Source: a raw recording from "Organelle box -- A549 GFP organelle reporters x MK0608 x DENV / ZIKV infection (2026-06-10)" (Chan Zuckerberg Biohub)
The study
Live A549 human lung adenocarcinoma cells carrying a GFP organelle marker and an mCherry virus reporter are filmed with or without dengue or Zika virus, and with MK-0608 (an inhibitor of viral genome replication) or its solvent DMSO.

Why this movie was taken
It is one field of many in a systematic collection, not chosen for what it shows. This well is uninfected and has 30 µM MK-0608, so it shows drug without virus; other wells with this marker are uninfected with DMSO, or dengue-infected with DMSO or drug. Top left: GFP-SEC61B (endoplasmic reticulum), maximum projection that may not span the cells' depth. Top right: label-free phase, one plane. Bottom left: mCherry pAL40, a dengue infection sensor; from general knowledge, such sensors are anchored in the endoplasmic reticulum and move to the nucleus when cut by viral protease. Bottom right: merge, GFP green, mCherry magenta. Spinning-disk confocal, 0.352 µm per pixel, four frames at 0, 6, 12 and 18 h after the first frame. Display uses gamma 0.7 and fixed contrast; bright parts can saturate. Bleaching, drift and focus are uncorrected. Cells can move, divide or detach unseen between frames.

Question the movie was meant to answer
In uninfected cells with MK-0608, what do the endoplasmic reticulum marker, the sensor and the cells look like over 18 h, and does anything change?

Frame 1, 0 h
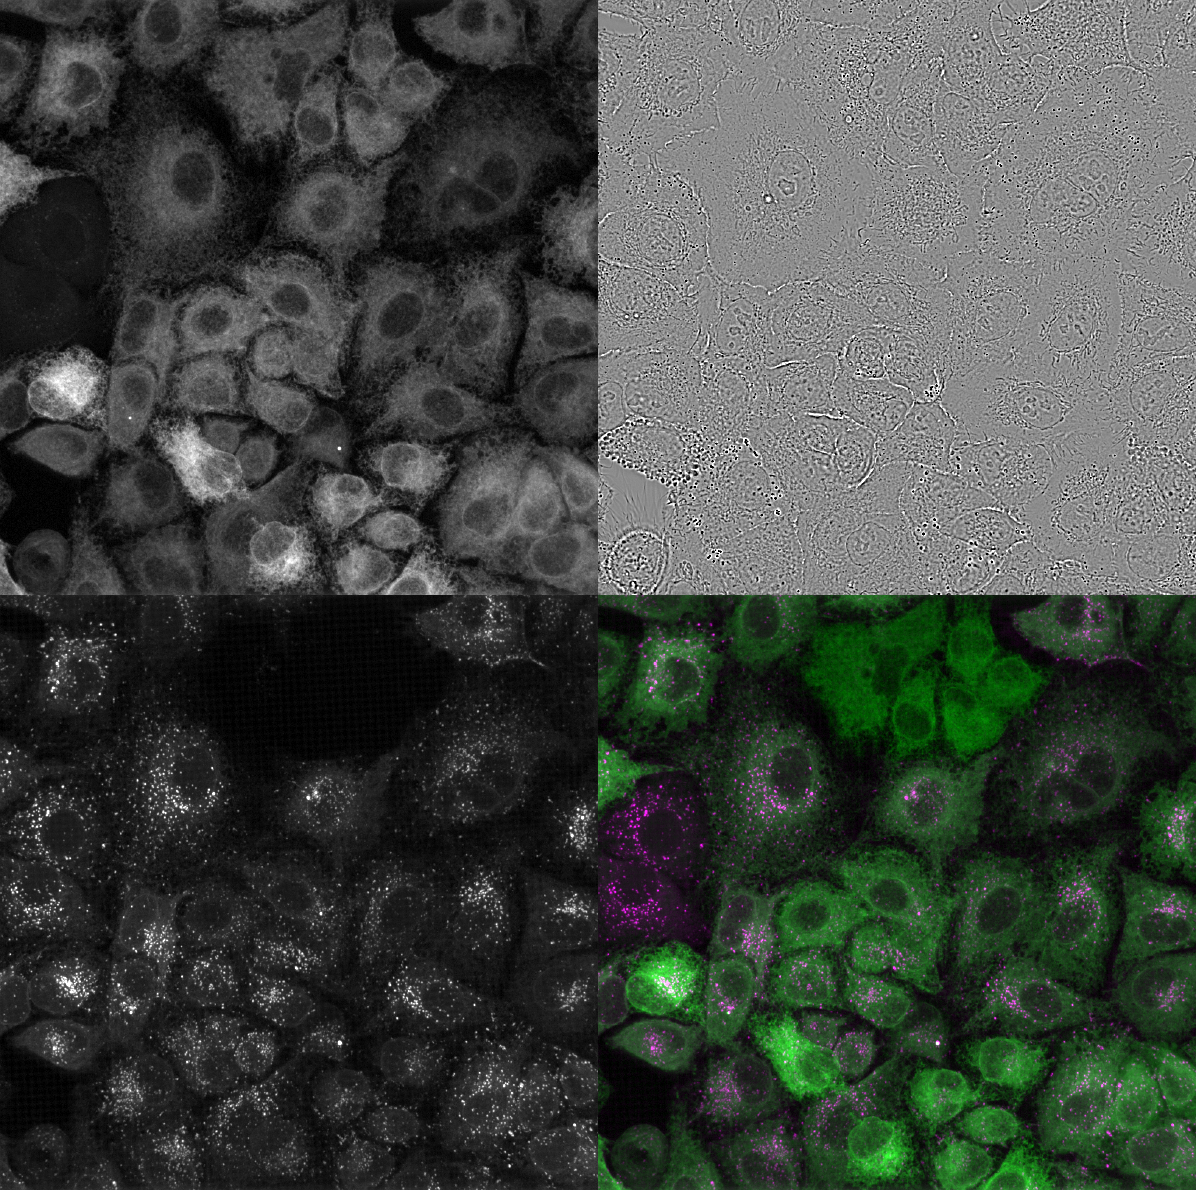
These A549 lung epithelial cells carry GFP on SEC61B, a tail-anchored subunit of the translocon through which new proteins enter the endoplasmic reticulum (ER). The marker therefore outlines the nuclear envelope, which is continuous with the ER, and the sheets and tubules beyond it. Dengue remodels these membranes to copy its RNA, and its protease should cut the ER-anchored mCherry sensor and send the reporter into the nucleus. MK-0608, a nucleoside analogue, blocks viral RNA synthesis; with no virus here, the well tests whether the drug alone disturbs the ER, the sensor or the cells.

At the start the ER looks ordinary: SEC61B rims the nuclei, is dense around them and thins into a lacy periphery. Its level varies widely between neighbours, probably reflecting unequal expression. Two adjacent cells have almost no SEC61B yet carry sensor, while one cluster has SEC61B but almost no sensor, so that cluster could not report cleavage. Elsewhere the sensor leaves nuclei somewhat dimmer than the cytoplasm around them, as expected without protease, but much of it sits in juxtanuclear puncta rather than an even ER pattern. These may be lysosomes holding degradation-resistant mCherry, since red proteins of this family can outlast their fusion partners there [PMC10085801], or aggregates.

Most cells are spread and in contact, forming a nearly continuous layer. One near the lower left corner is rounded, with ER wrapped in shells around an irregular zone that excludes both reporters and has no nuclear rim. It is probably in mitosis, so the layer is probably already cycling. Without an earlier frame, none of this can be attributed to the drug.

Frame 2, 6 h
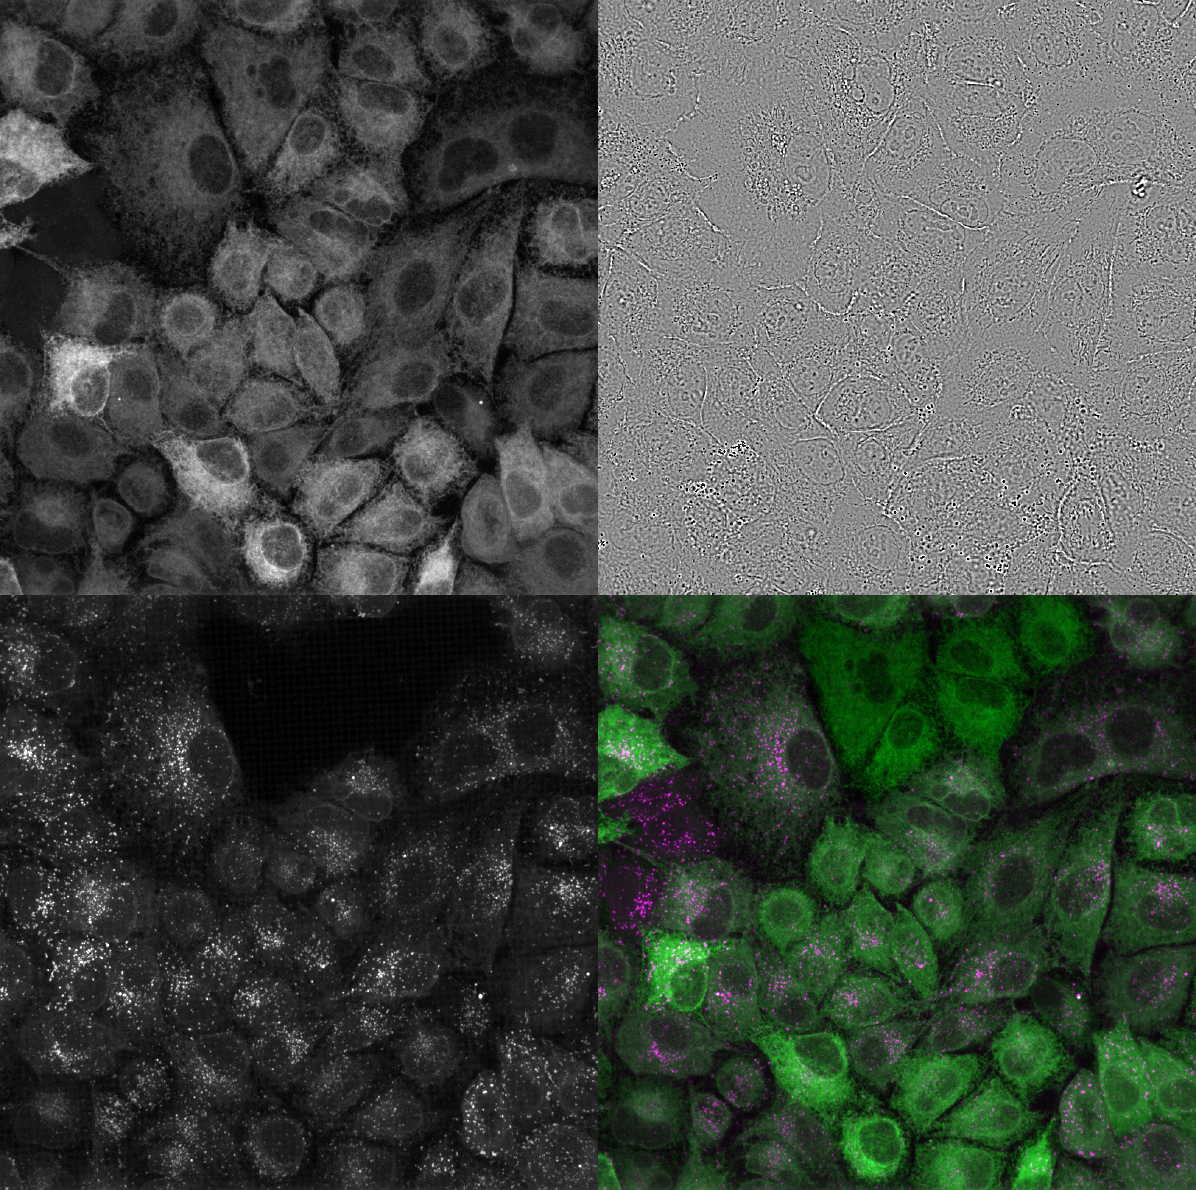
The layer stays alive, motile and probably cycling while its ER and sensor keep their organisation, so six hours of filming in MK-0608 alone brings no obvious disturbance. Cells slide past one another and change shape: several right of centre are now elongated, and cells occupy the bare patch near the lower left corner, by migration, spreading or division. One cell near the lower right corner looks mitotic: in it SEC61B is packed around an elongated zone with no smooth nuclear rim, and sensor puncta are pushed outward around that zone. The mitotic-looking cell seen at the start is no longer recognisable, but six hours is too long to link it, or most small cells, to descendants or parents.

SEC61B still outlines nuclei and fades into a reticular periphery. In one strongly expressing cell, ER that was heaped on one side now surrounds the nucleus, probably repositioning as the cell moved rather than stress.

The sensor still does not accumulate in nuclei, as expected without viral protease, and faintly rims some of them, supporting partial ER anchoring. Its puncta persist near nuclei. The cells with SEC61B but almost no sensor stay that way, which fits stable differences in expression between cells rather than drug-induced loss.

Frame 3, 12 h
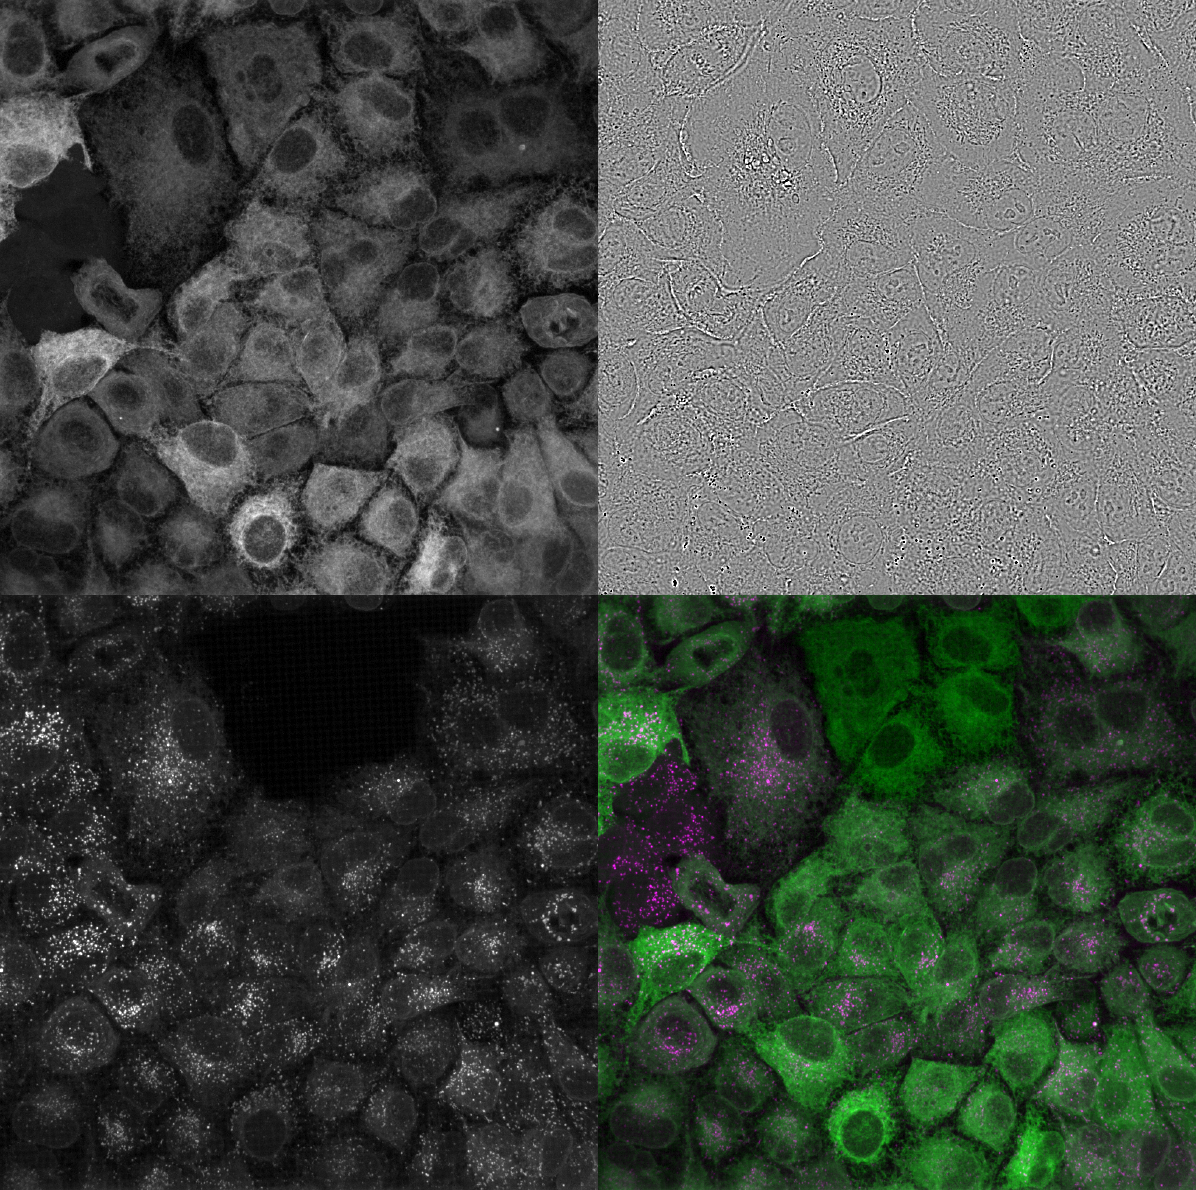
The layer is probably still cycling in the drug: at least three cells now look mitotic, against one at each earlier time, though such small numbers do not show a rise. In each, beside the SEC61B-poor cells, near the upper left corner and at the right edge, a smooth-rimmed nucleus is replaced by an irregular or bar-shaped zone that excludes SEC61B, with ER packed around it; at the right edge, strips of ER break the zone into separate patches. In dividing human cells the spindle works inside such a membrane-poor exclusion zone, with ER densely packed beyond it [PMC9066052]. Without a DNA marker the stage is uncertain, and frames six hours apart cannot show whether these divisions finish or stall. The mitotic-looking cell near the lower right corner at 6 h is no longer recognisable, which gives no support to a long arrest.

Right of centre, compact, closely packed cells replace the elongated ones, probably through both division and migration.

Sensor puncta ring the excluded zone in the right-edge cell, probably displaced by the spindle. Interphase nuclei stay no brighter in sensor than the cytoplasm around them, so there is still no sign of cleavage. Just above the right-edge mitotic cell, a separate interphase cell or closely apposed pair already shows two nuclei with puncta beside them. Elsewhere the ER keeps its rims and lacy periphery, and the sensor-poor cluster persists, so the drug alone causes no obvious disruption.

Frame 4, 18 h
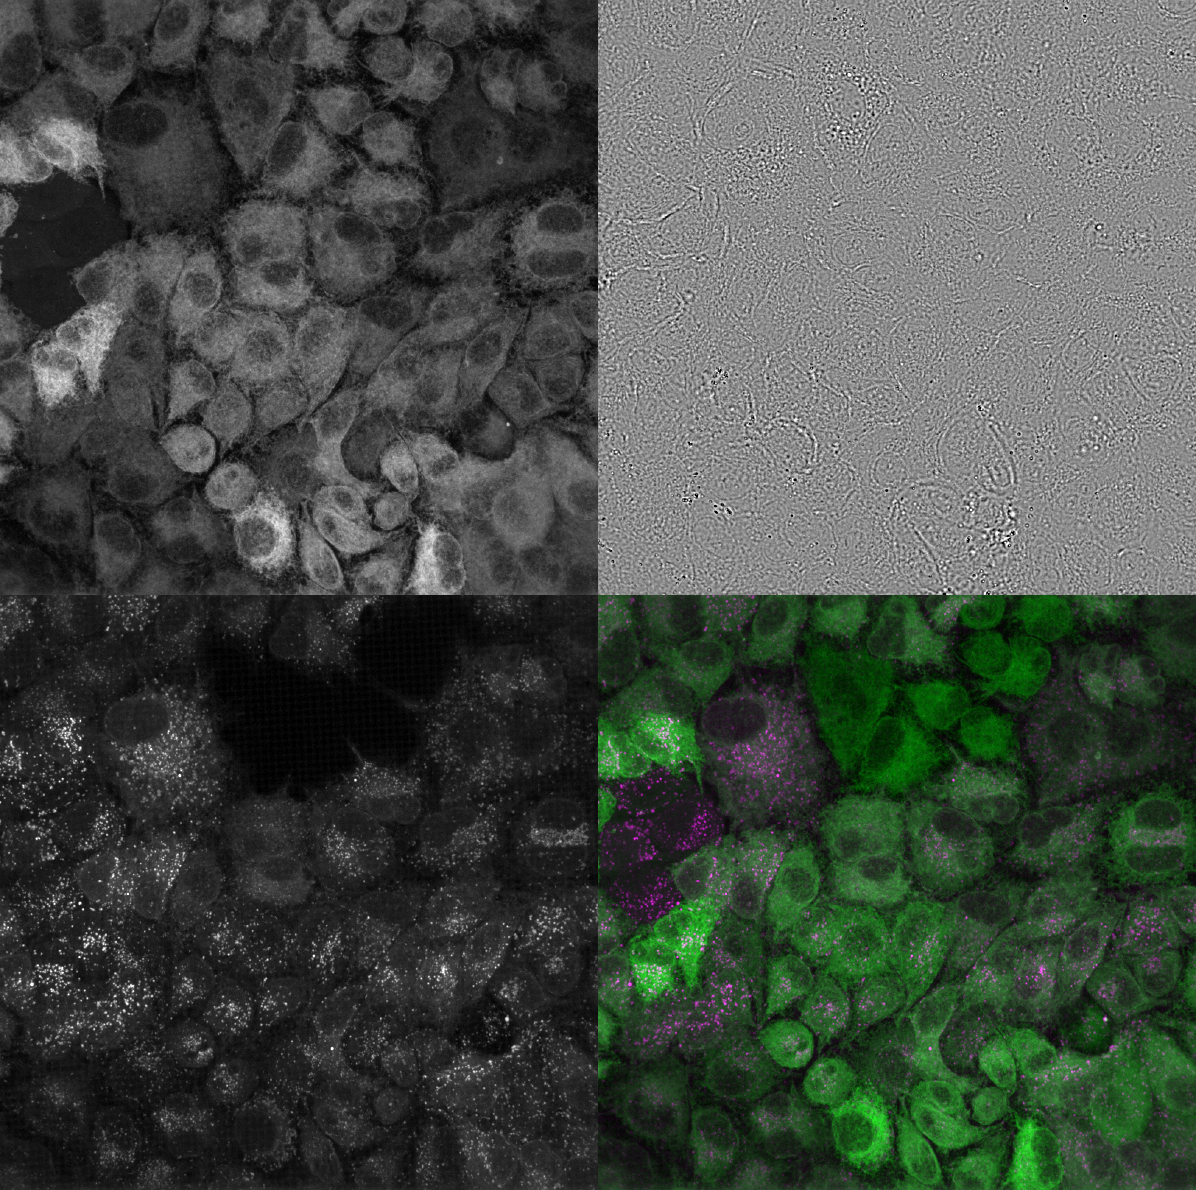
At least some divisions probably finish in the drug. None of the three mitotic-looking cells is recognisable now, and two interphase nuclei, each rimmed by SEC61B, lie beside the SEC61B-poor cells, where one was, with sensor puncta between them; they fit recent daughters. The two nuclei at the right edge, with sensor puncta now banded between them, are different: they were already paired at 12 h, above the mitotic cell, so they are a binucleate cell or an older pair rather than its daughters.

The sensor-poor cluster acts as a natural, imperfect lineage tag: its upper-right part held two large cells at 6 and 12 h and now holds about four smaller ones, still without sensor. That suggests division with inherited expression state, but the same part held three small cells at the start, so cells come and go. A sensor-bearing cell has also pushed in from above, and the cluster's sensor-free territory has shrunk by about a third since 12 h. Compact, rounded cells in the lower centre may be just before or after mitosis, or loosening.

In the large cell near the upper left, the nucleus has moved about 20 µm to the other side while the puncta stay roughly in place and form a looser field, probably organelle repositioning. Elsewhere SEC61B keeps its rims and lacy periphery, and the sensor still does not accumulate in nuclei. Over 18 h the layer crowds, with no obvious drug-induced ER disruption or sensor cleavage; a modest slowing of growth would need matched DMSO cell counts to detect.

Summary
Uninfected A549 cells kept rearranging, crowding and probably dividing for 18 h in MK-0608 while their ER stayed recognisably the same. SEC61B, part of the ER translocon, outlined nuclei and a lacy periphery at every time point. The sensor, which viral protease should cut and send to the nucleus, stayed mostly cytoplasmic, much of it in puncta near the nucleus.

At 0 h the cells formed a nearly continuous layer, and by 6 h they had filled most of its gaps and reshaped, some elongating. Mitotic-looking cells, with ER packed around zones excluding SEC61B, appeared at 0 h (one), 6 h (one) and 12 h (at least three). None remained recognisable six hours later, and an interphase pair where one had been suggests that some divisions finished.

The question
Largely answered at this resolution. ER organisation and sensor location show no obvious change across all four frames: SEC61B keeps its nuclear rims and reticular periphery, and interphase nuclei stay somewhat dimmer in sensor than the cytoplasm around them. The cells do change, becoming more crowded by 12 and 18 h; no widespread death or detachment is evident. Phase contrast flattens by 18 h, probably from focus, so it adds little there.

This movie alone has no pre-drug frame or comparison, but other fields of the dataset help. Two uninfected DMSO fields show the same ER pattern, juxtanuclear puncta, mitotic-looking cells, crowding and similar nuclear-to-cytoplasmic sensor ratios, so none of these features needs the drug. In a dengue-infected DMSO field the sensor fills many nuclei by 6 h and SEC61B gathers into dense juxtanuclear masses by 12 h; neither happens here. The sensor also reaches many nuclei in an infected field given the drug, though later, so the drug does not prevent it from responding. Its absence from nuclei here is therefore a meaningful negative in cells that carry it.

A modest effect on growth or on reporter levels is not excluded, because only a few fields were compared. Six-hour gaps hide the course of individual divisions.

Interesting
In the large upper-left cell, sensor puncta coincide roughly with phase-visible granules from 0 to 12 h. The puncta may be reporter in lysosomes, perhaps delivered by ER turnover; red proteins of this family can persist there after their fusion partner is cut away [PMC10085801]. Similar puncta in uninfected DMSO cells mean the drug need not cause them. Confidence is low to moderate, since phase is a single plane and both signals favour the thick region near the nucleus. LAMP1 or LysoTracker co-imaging, and blocking lysosomal degradation or autophagy, would test this.

Cells poor in SEC61B or in sensor remain as recognisable groups for 18 h, which suggests stable, possibly inherited expression differences. Sensor-poor cells could be scored falsely as uninfected. Persistence is clear, but inheritance is uncertain: part of the sensor-poor cluster goes from three cells to two and then about four, so its count does not cleanly show division. Frequent imaging with lineage tracking, plus dengue antigen staining in infected wells, would test both.

The large upper-right cell appears to hold two nuclei at all four times, with small cells pressed against its upper edge at 18 h. It may be binucleate from failed cytokinesis, already present before filming and so not attributable to drug treatment during the movie; large cells with two nuclei also occur in DMSO. Confidence is moderate. DNA and membrane labels in three dimensions, compared across DMSO and drug wells, would test this.

